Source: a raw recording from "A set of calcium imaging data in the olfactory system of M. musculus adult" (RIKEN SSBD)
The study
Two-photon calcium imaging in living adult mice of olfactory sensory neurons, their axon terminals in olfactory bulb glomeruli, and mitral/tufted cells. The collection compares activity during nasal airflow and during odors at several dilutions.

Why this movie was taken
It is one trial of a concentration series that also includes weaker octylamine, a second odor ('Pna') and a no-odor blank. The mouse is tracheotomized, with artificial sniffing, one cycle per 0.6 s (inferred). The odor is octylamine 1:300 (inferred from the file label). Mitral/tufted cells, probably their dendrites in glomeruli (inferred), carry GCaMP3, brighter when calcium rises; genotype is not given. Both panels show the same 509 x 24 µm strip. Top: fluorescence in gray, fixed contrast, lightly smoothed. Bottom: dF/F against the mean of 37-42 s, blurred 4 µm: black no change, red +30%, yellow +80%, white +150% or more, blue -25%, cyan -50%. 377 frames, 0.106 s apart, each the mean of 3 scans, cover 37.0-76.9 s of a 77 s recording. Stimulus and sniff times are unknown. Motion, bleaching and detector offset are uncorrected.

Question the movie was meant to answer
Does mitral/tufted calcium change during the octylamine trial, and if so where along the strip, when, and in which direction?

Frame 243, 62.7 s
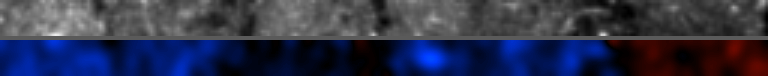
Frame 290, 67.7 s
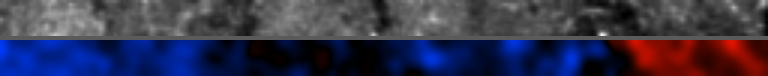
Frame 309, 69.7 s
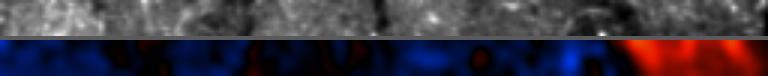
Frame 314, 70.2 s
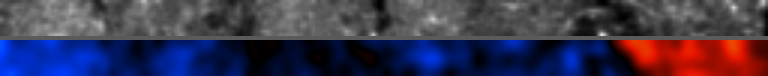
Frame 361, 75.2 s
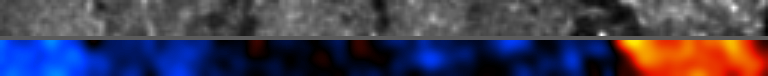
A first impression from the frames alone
Odor history reverses the far glomerulus's response to loss of the sniff rhythm, with a similar late level at every dilution. Seen: from about 70 s the sniff-following territories fall, while this one climbs over seconds from about 25% to about 44% and holds to the end. From the notes' comparison, the same dendrites fall about 18% in the blank but reach about 43% after 1:2700 and 1:8100. A 27-fold change in odor would be expected to leave different residues. The late level is well below the roughly 115% peak, so indicator saturation does not easily explain the match. Inference: odor exposure may leave a concentration-independent persistent state, such as tonic depolarization of external tufted or mitral tufts, or saturated retention of a sticky amine on mucosa or tubing. Either could be unmasked when airflow or sniff-driven inhibition stops.

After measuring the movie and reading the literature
After octylamine, stopping sniffs excites one glomerulus
In one mouse, one patch of olfactory-bulb output dendrites that normally dims when the artificial-sniff rhythm stops instead brightened in three of three trials with octylamine and in neither of two trials without it; the cause was not tested.

The tests that would settle the cause cannot be run here: no axon-terminal movie of this glomerulus, no odor or airflow record, no repeats. What follows is an observation in one glomerulus of one mouse.

Mitral/tufted dendrites in this strip brighten with each artificial sniff even without odor. Near 70 s the rhythm ends in all five movies, and G1, which follows it, dims. In the blank the far glomerulus also dims, to -18%. In three of three octylamine trials it instead steps up by 16-22 points, reaching 41-44%; in the blank and Pna trials (two of two) it falls. The first reader's observation is therefore confirmed, as an octylamine effect within this set rather than an effect of odor history in general.

The argument from dose is weaker. The response to the odor itself is equally flat, peaking at 114-115% at every dilution, so saturated receptors would explain a similar residue. I first read the late slopes as dose-ordered, but with errors that respect slow fluctuations only the 1:8100 decline is suggestive, so they neither favour a depleting residue nor support a fixed state.

In two of three octylamine trials (1:2700 and 1:8100) the far glomerulus had already inverted its sniff phase before the stop: it was below its running mean at the neighbours' peak in 9 of 10 and 8 of 11 cycles, against none of 11 in blank or Pna. The inversion fills the territory and ends at its border. Phase alone cannot tell suppression from a long delay, but a rise when the rhythm ends favours suppression.

The 1:300 trial, the main movie, counts against a simple account. It had the strongest odor but the lowest residue before the stop, no clear inversion, and a rise that began about 0.35 s before the rhythm ended. Adaptation and the weak rhythm in G4 in that trial may explain this, but that is untested.

Lingering amine flushed by each sniff is my best guess, at even odds. A persistent cell state held down by sniff-driven inhibition, or octylamine leaking back when the pump stops, remain possible. The absence of an after-effect in G3 after Pna is weak evidence against a general cell state.

The nearest paper I opened, PMC8059884, reports glutamate signals that return slowly after odor offset. What I did not find in print is the rise at the end of the rhythm and the preceding inversion. The likely source paper and the key after-image papers were not readable, so that absence is weak.

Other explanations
1. Persistent M/T or external tufted state outlasting odor, released from sniff-driven inhibition (about 25%). For: persistent mitral discharge after odor is a cited title (Matsumoto 2009, in the references seen). Against, weakly: G3, driven to +53% by Pna, shows no residue (-3 mid, -3 late), but it is another glomerulus and a smaller response.
2. Valve, flow or odor back-leak event near 70 s (about 20%). For: no stimulus or airflow record; 1:300 rises early; the step size is similar at all doses. Against: residue in 3 of 3 and inversion in 2 of 3 precede 70 s; no comparable rise in blank or Pna, though octylamine back-leak alone would also be octylamine-specific. Not excluded.
3. Motion, focus, bleaching, display or averaging artefact (about 3%). Against: drift within a trial about 0.2 px or less; neighbours fall while this territory rises; sharp border; gray and colour agree.
4. Dose-free switch-like state, the first reader's proposal (a subset of rival 1, at most 10%). Neither shown nor excluded; saturation explains the match without it.

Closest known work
Nearest opened: PMC8059884 (passages): glutamate signals onto mitral/tufted dendrites include prolonged increases returning slowly after odor offset. Same: activity outlasting odor. Left as new: the rise when the sniff rhythm ends (3 of 3) and the inverted sniff phase before it (2 of 3). It cites Matsumoto 2009 (persistent mitral discharge) and Patterson 2013 (odor afterimage); neither read (Patterson tried, a check, closed).
PMC7378796 (passages): sniff-locked calcium in sensory terminals and mitral/tufted cells; no sniff cessation after odor in the passages read.
PMC4219419 (passages): occasional mitral off-responses, following odor offset, not sniff offset.
PMC7073388 (passages): GCaMP3 in amine (TAAR) glomeruli including mitral/tufted cells; stronger respiration locking during odor; no late reversal in the passages read.
PMC6056506 (passages): TAAR glomeruli have EC50s of about 1e-11 to 1e-8 M for phenylethylamine and isopentylamine; saturation here is plausible, but this glomerulus's receptor is unknown.
PMC3027679 (passages) and PMC3626767 (passages): flow and odorant adsorption shape bulbar responses; not this result.
Tried and closed: checks.

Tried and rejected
Drift, bleaching and saturated pixels as causes: rejected. Could averaging or excerpting produce it? Each frame averages 3 scans and the sniff spans about 5.7 frames, so the rhythm is not aliased; the colour blur is 4 um against a territory some 60 um wide; the inversion appears in both panels. Absolute dF/F does depend on detector offset (about +103 to +136% late in gray), the sign does not. The excerpt starts at 37 s and ends at 77 s, so earlier history and the later course are unseen. My own dose-ordered late slopes: withdrawn after block-jackknife errors. Inversion in 1:300: not established (6 of 11 cycles). General effect of any odor: not supported (Pna). Not testable: acquisition order, axon terminals.

